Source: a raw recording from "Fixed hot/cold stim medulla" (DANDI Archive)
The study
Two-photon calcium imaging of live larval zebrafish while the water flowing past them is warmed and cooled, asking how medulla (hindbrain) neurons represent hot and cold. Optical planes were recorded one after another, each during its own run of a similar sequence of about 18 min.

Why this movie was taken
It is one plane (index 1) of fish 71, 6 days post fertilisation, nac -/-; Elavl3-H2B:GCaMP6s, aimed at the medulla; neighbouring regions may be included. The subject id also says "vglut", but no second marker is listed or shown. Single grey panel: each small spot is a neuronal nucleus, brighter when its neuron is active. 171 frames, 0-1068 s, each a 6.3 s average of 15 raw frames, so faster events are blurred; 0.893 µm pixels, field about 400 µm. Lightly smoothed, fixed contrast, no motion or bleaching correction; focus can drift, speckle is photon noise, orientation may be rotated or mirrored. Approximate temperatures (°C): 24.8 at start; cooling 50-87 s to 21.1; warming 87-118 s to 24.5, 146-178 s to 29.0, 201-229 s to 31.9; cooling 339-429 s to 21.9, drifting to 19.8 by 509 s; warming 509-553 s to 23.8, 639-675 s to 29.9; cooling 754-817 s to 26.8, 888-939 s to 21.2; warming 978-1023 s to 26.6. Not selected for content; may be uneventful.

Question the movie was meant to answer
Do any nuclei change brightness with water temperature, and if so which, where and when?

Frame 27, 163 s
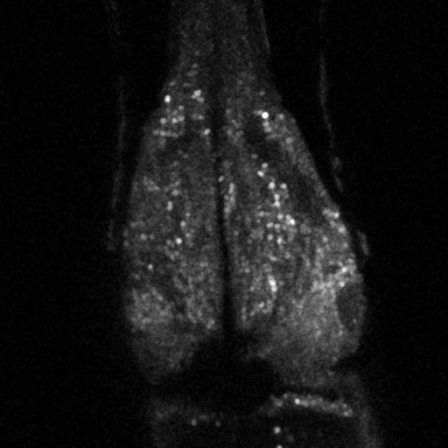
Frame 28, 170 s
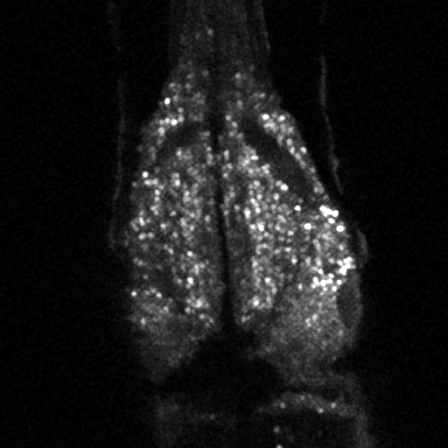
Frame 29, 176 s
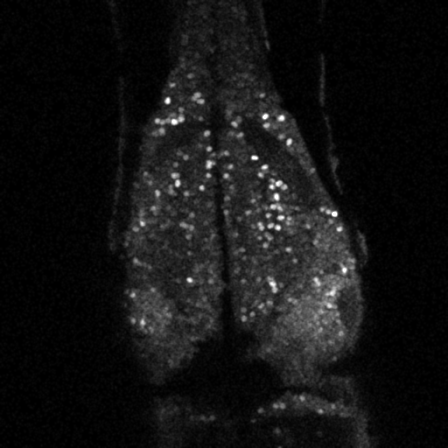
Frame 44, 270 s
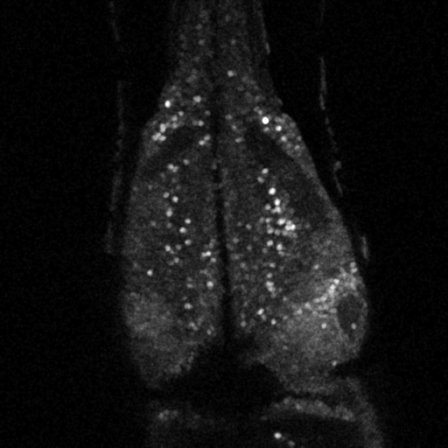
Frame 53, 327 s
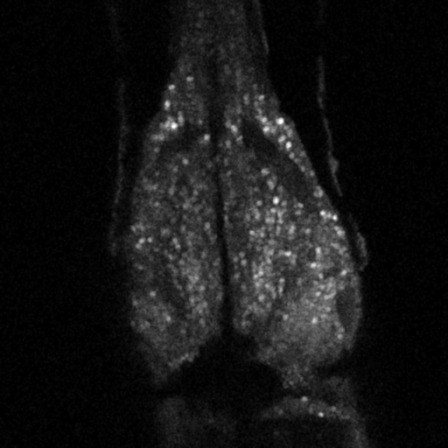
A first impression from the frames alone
Dense, reproducible cold-linked ensemble in a putative granule-cell field. The field fills with discrete bright nuclei in all three coolings into the low 20s (57-88 s, 396-515 s, 911-974 s), with recurring bright edge nuclei, and becomes diffuse on each rewarming. Shoulder nuclei stay comparatively stable, and the field was diffuse at 364 s when cool-plane spinal-ward nuclei were already visible. Granule cells are expected to receive sensory input, but so many neighbouring cells holding activity for over 100 s of cold suggests a sustained thermal-state or arousal signal rather than a transient cue. Cell identity is inferred from position.

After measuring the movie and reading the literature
Dense hindbrain cell cluster stays active while cold
In one zebrafish larva, many cells in a tight hindbrain cluster brighten in each of three coolings to the low 20s °C and stay bright through cold lasting more than a minute; a second larva shows a similar cold-linked cluster whose response weakens during the cold.

What cannot be tested comes first: there is no static nuclear marker, granule-cell label, behaviour record or flow control. Cell identity and cause are therefore inference.

At the head-ward end of the hindbrain of fish 71 lies a dense field of small nuclei. It looks nearly uniform when warm and fills with discrete bright nuclei in cold. Field brightness averaged 93, 116 and 109 in three coolings and 60-70 in six warm epochs. Picking nuclei from bright frames, 21 of 24 follow cold; picking them only from warm frames, which does not favour responders, 20 of 26 do, and 9 of 26 exceed every warm epoch in all three coolings, against 2 of 135 in the trunk. The observation is confirmed. It is the densest cold-linked spot but not the only one: spinal and tectal nuclei include cold-linked cells, shoulder nuclei fluctuate, and the smaller left field barely joins.

Could the recording have produced it? Averaging over 6.3 s, smoothing and fixed contrast cannot create a rise in one field while the trunk stays level; gamma was undone and saturation was at most 0.14%. A single plane could shift in depth. At 830-885 s the skin matches a cold epoch about as well as two cold epochs match each other, yet the field is off; other warm epochs match less. A similar matched warm epoch exists in fish 72. A local tilt remains possible.

Temperature level predicts held-out blocks with R2 0.84, cooling rate 0.48. During the long hold the cold cells do not decay (dF/F 1.55 to 1.91). Early switch-off on rewarming appeared in one cooling only and is not claimed. Two trunk-wide bursts did not recruit the field (0.89x, 0.76x). Sustained thermal state is thus supported for this fish, arousal is not.

Fish 72 repeats it in a comparable field (24 of 30 nuclei, looser test), but trunk nuclei also join (62 of 142), image shift tracks temperature, and the response falls from 3.22 to 1.68 in the hold; level still predicts after trunk normalisation (0.68). Deeper planes of fish 71 do not test the field; fish 94 is broadly cold-activated.

The nearest known result is sustained luminance coding by zebrafish granule cells (PMC11255392); hindbrain calcium surges at 11 °C are also known (PMC8996001). Left as new is a sustained mild-cold signal in a compact, putatively granule-cell field. No source paper was located. I hold the neural, cold-linked reading at about 85% and the granule-cell version at 38%.

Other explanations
(1) Depth or tilt change with temperature, ~8%. For: no static marker, most warm epochs partly off-plane, fish 72 shift r=0.95. Against: matched-plane warm epochs in both fish have the field off; motion explains 3% of the trace.
(2) Temperature dependence of indicator brightness, ~2%. Predicts a uniform change; fish 71 trunk ratio 1.01-1.03 and left field barely moves. In fish 72 a global component is present, but the field remains after division by trunk (CV R2 0.68).
(3) Direct cold-induced calcium rise in sensitive cells rather than synaptic input, ~15%. Would be level-like and reversible, as seen; PMC8996001 reports a broad rise on cooling to 11 °C. Against: mild 20-24 °C and strong regional differences. Spinal and tectal cold-linked nuclei do not discriminate.
(4) Flow change accompanying cold water, lateral-line driven, ~10%. Flow is not recorded. Graded rise along a continuous ramp argues against an abrupt switch, not against a graded flow change.
(5) Arousal or motor state, ~10%. Bursts do not recruit the field (2 bursts, one fish); behaviour untested.
(6) Purely phasic cooling cue: rejected for fish 71 (held-out R2 0.48 against 0.84, no decay in hold). In fish 72 rate alone fails, but adding it raises R2 from 0.77 to 0.81 (0.68 to 0.78 normalised) and dF/F falls 3.22 to 1.68, so that response is tonic plus adapting.
(3)-(5) are alternative causes of a real signal, so estimates overlap.

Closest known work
Nearest, opened (passages): PMC11255392. Larval zebrafish granule cells give sustained, thresholded, graded and history-dependent luminance responses. Same: tonic state-like sensory coding in granule cells. Differs: vision, labelled granule cells, seconds. What is left as new: temperature as the variable, mild cold (about 20-24 °C), duration over a minute, a compact field; with granule identity unproven here.
PMC8996001, opened: elavl3:nls-GCaMP6s larvae; hindbrain and pretectal calcium rises within about 30 s of cooling to 11 °C, stays up, falls on rewarming. Same direction and nuclear indicator; much colder, described as a surge.
PMC13742151, opened: cold-responsive lateral parabrachial neurons in mice; other species and nucleus.
PMC10368569, opened: granule-cell anatomy review; no thermal passage returned. PMC6491863, opened: lateral-line and vestibular nuclei as sources to cerebellum; no thermal passage returned. Other search hits were not opened.

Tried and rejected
Hysteresis as a general property: clear in the long cooling only (20 of 21 cells), not the other two (12 and 11 of 21), so dropped. Activity-based detection inflated counts, so warm-frame detection was added; the strict count fell from 13 of 24 to 9 of 26 or 6 of 21. Confinement to one cluster: dropped, since spinal and tectal nuclei include cold-linked cells. Plane matching with neuronal regions: no warm frame matched, and activity itself changes that texture, so skin boxes were used. Adding lag raised held-out R2 only 0.84 to 0.865; adding rate or motion to the level model lowered it to 0.83 and 0.81. Field edges were set by eye. Whole-plane cold counts in fish 72 and 94 not used as field evidence.

